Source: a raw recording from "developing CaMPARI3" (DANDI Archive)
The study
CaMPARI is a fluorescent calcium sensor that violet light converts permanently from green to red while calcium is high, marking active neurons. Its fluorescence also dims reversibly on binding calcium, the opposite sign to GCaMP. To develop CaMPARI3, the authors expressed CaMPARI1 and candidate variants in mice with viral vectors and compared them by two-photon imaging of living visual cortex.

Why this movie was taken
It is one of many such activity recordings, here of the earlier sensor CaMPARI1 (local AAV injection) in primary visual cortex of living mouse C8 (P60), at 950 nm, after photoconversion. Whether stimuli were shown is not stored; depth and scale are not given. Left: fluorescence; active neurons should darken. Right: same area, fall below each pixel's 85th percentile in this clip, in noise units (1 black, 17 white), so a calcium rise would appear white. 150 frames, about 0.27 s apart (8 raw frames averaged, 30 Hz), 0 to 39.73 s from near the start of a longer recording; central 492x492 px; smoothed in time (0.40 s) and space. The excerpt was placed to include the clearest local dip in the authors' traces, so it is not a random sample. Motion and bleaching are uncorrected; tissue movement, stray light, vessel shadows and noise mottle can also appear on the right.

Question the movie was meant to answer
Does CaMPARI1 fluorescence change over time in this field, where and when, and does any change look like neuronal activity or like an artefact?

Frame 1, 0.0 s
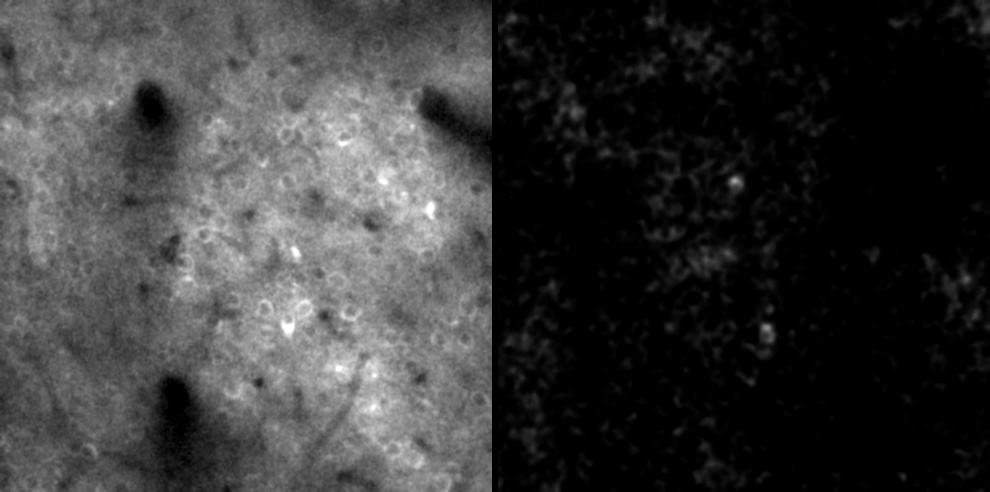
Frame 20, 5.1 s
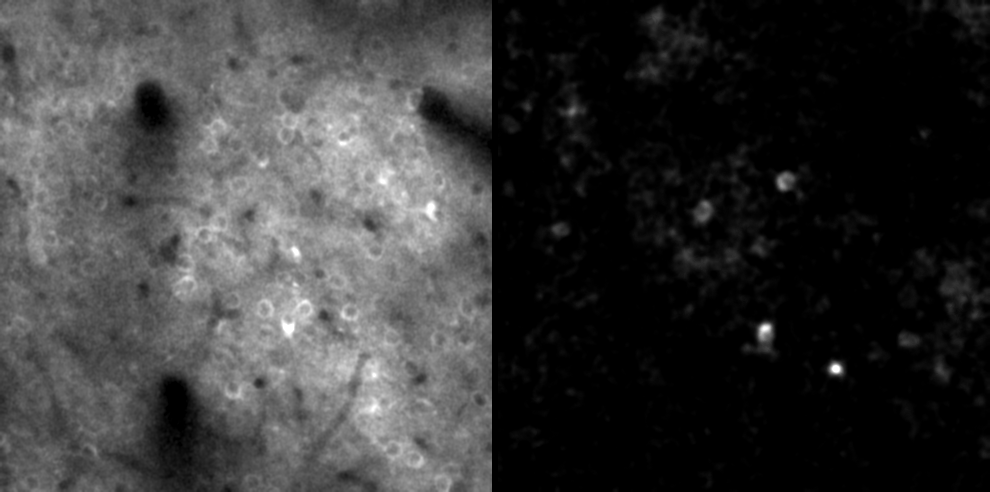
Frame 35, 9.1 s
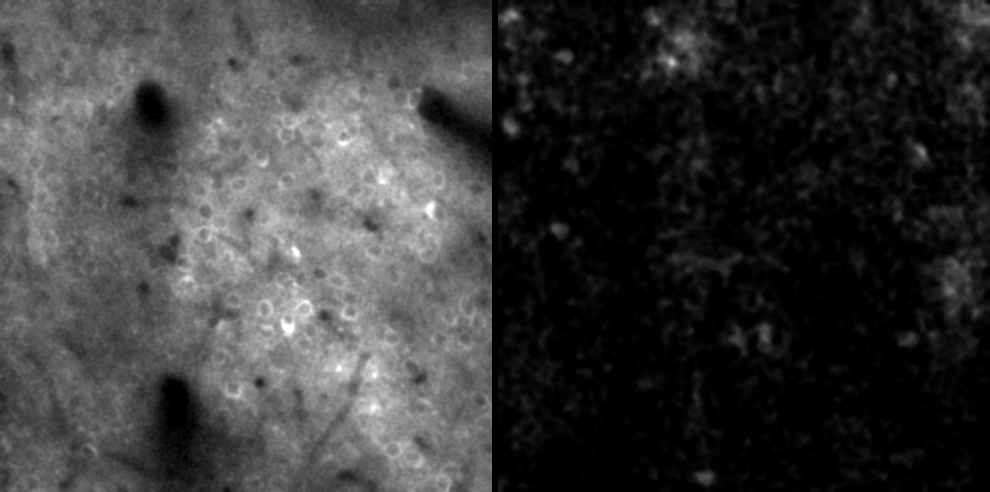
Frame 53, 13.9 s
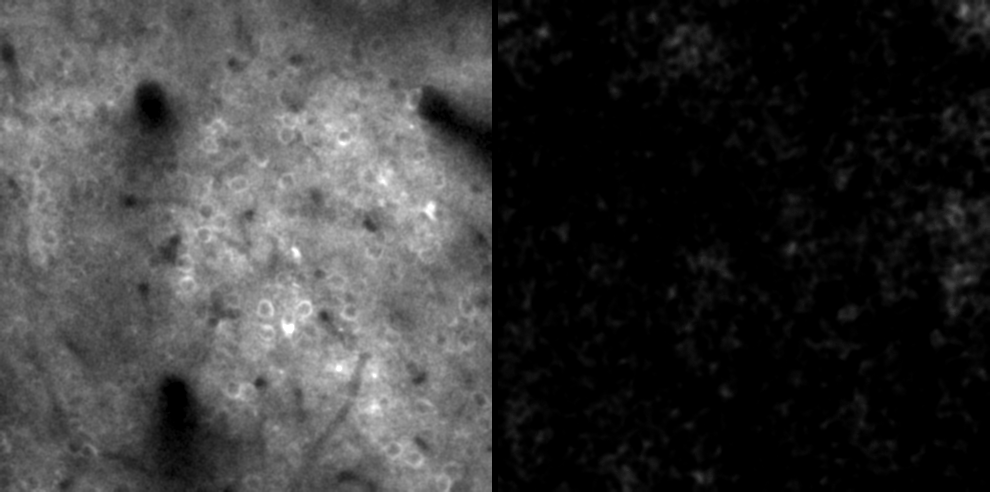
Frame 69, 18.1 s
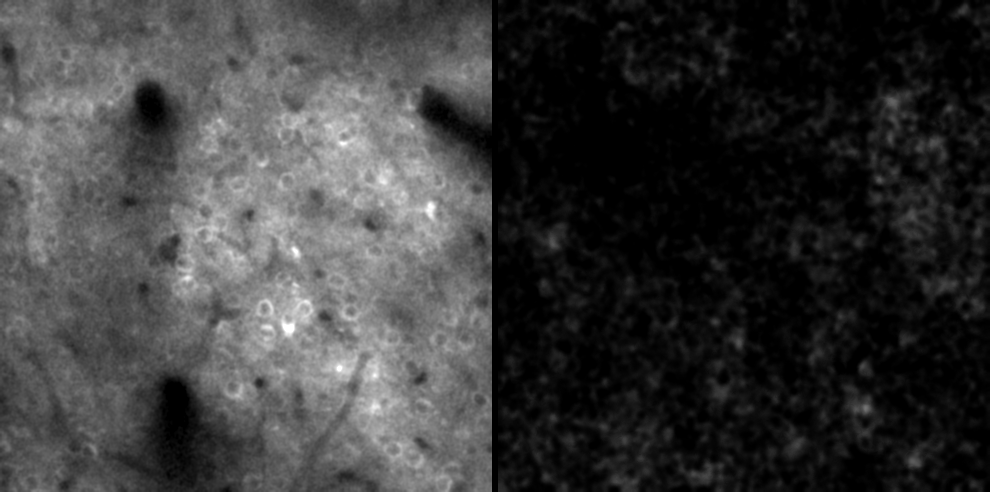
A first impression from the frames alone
Near-synchronous somatic bout at 4-5 s without the field-wide dimming that accompanies later bouts. Several separated cells dim almost together by 4.3 s and mostly recover by 8.5 s, while most of the field stays dark in the dip map apart from local patches. This dissociates somatic synchrony from the field-wide signal. On the inferred 12 s cycle it falls in the blank, so it could be spontaneous ensemble activity, a response after stimulus offset, or activity linked to movement or arousal. It also means diffuse dimming is not simply blur from several active somata.

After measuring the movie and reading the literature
Seven spots dim together before the likely stimulus
About four seconds into the recording, seven scattered spots in mouse visual cortex, most looking like neurons, dimmed within a second of each other while the tissue around them changed little, at a time when the screen was probably blank.

What cannot be tested comes first: no stimulus log, running, pupil or anaesthesia record is available, and only 40 s of 321 s was seen. That the screen was blank and the activity spontaneous is inference.

What is seen is one bout. About four seconds in, seven of seven sites passing a 5 SD test darken locally by 6-16%, with half-onsets inside 0.81 s. The reader named five. Five of seven recover by about 7 s; two stay dim and dim again near 10 s. The brightest, the 'compact cell', is too small to be called a soma with confidence.

Lateral motion below 0.1 px predicts at most 0.3%, although a small shift does coincide. Averaging 8 frames and 0.40 s smoothing widen events and blur onset order, but cannot create local falls at separate sites. The per-pixel 85th-percentile map probably hid a real 0.6-1% neuropil fall; I therefore measured the left panel. The excerpt was chosen for its clearest local dip, so it cannot give a rate. It need not have been chosen for this bout: a cell at (205,235) dims more, about 20%, at 23 s.

The dissociation is relative. Tissue fell a median 0.64% here and 4.17% at 33 s. Loose detection gives 9 against 8 sites in those windows; strict detection gives 7 against 2. Sliding the strict test over the clip, this is its only episode with five or more dips and under 1% neuropil fall. Generally, more dips go with more neuropil fall (r=0.51 here, 0.56-0.77 elsewhere). Around six of seven sites the fall is at most 1.5% by 13-18 px, so these sites did not spread a field-wide dip; out-of-plane sources of later dips remain possible.

Timing is the most useful new result. Across five CaMPARI1 recordings all 15 cycles fall fastest at 7.2-9.05 s of a 12-s cycle counted from recording start; the pooled period is 12.03 s. A CaMPARI3 movie labelled as visually stimulated shares the phase. A 4 s grating with 8 s gray, used in PMC9871923, would fit. The bout then precedes the first stimulus. Against a separate ensemble, three of seven sites also dim in most stimulus windows.

Synchrony exceeds a blank-only shuffle (p=0.0015), but not a whole-clip shuffle (p=0.13). A comparable blank bout by the strict test appears in one of four other CaMPARI1 movies; a looser, uncorrected test gives three of four.

The nearest known work, PMC8376248, already describes spontaneous V1 ensembles. What is left is one example with an inverse-sign sensor. It is an ordinary kind of event.

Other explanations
(1) Chance overlap of independent spontaneous events, ~18%. For: whole-clip shuffle p=0.13, and the window was picked after seeing the movie. Against: blank-only shuffle 8 v 95th percentile 5, p=0.0015, highest of 51 (overlapping) strict blank windows.
(2) Response to a stimulus or screen event before or at recording start, or an offset response, ~12%. For: what preceded frame 19 is unknown. Against: no clear field dip before 8 s; 5 of 7 sites do not recur at that phase.
(3) Arousal or movement driving real activity: not separable from the main explanation; a 0.09 px shift coincides.
(4) Motion or focus artefact, ~5%. Lateral motion predicts 0.02-0.31% v 6-16% observed, and neighbours are unchanged; axial motion is argued against only by the absence of matching rises.
(5) Display thresholding creates the dissociation: partly true. Neuropil did fall 0.6-1%, hidden by the map, but 4-7 times less than at 33 s.

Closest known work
Nearest: PMC8376248 (opened, passages): co-active layer 2/3 V1 ensembles in spontaneous and evoked activity, GCaMP6, awake mice, over weeks. Same kind of event with far more data. Left as new: only that one such bout is visible with CaMPARI1's reversible dimming, with a measured neuropil fall.
PMC9871923 (opened, passages): CaMPARI1 v CaMPARI2 dynamic recording in V1, 950 nm, 30 Hz, 4 s gratings then 4 or 8 s gray, lightly anaesthetised. Same sensor and region, probably a similar protocol; evoked dimming reported, spontaneous V1 bouts not in the passages read.
PMC5519560 (opened, passages): grating-driven V1 neuropil stronger and more reliable than neighbouring somata; state dependent. Explains evoked neuropil with sparse somata, not the reverse case here.
PMC4338011 (opened, passages): spontaneous V1 correlations rise under anaesthesia; out-of-plane motion can fake synchronous drops.
PMC6202339 (CaMPARI2): search result only, not opened.

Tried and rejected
Registration call failed on a library argument and was redone. Lateral motion and blur from active sites rejected as sufficient. My earlier wording that the bout's cells were mostly different from the driven set is narrowed to 4 of 7. My earlier 'similar numbers of sites' at 4 and 33 s holds only for the loose detector (9 v 8), not the strict one (7 v 2). The whole-clip shuffle came out against exceptional synchrony (p=0.13). An 8-s stimulus cycle rejected (R 0.16 v 0.97 at 12 s).

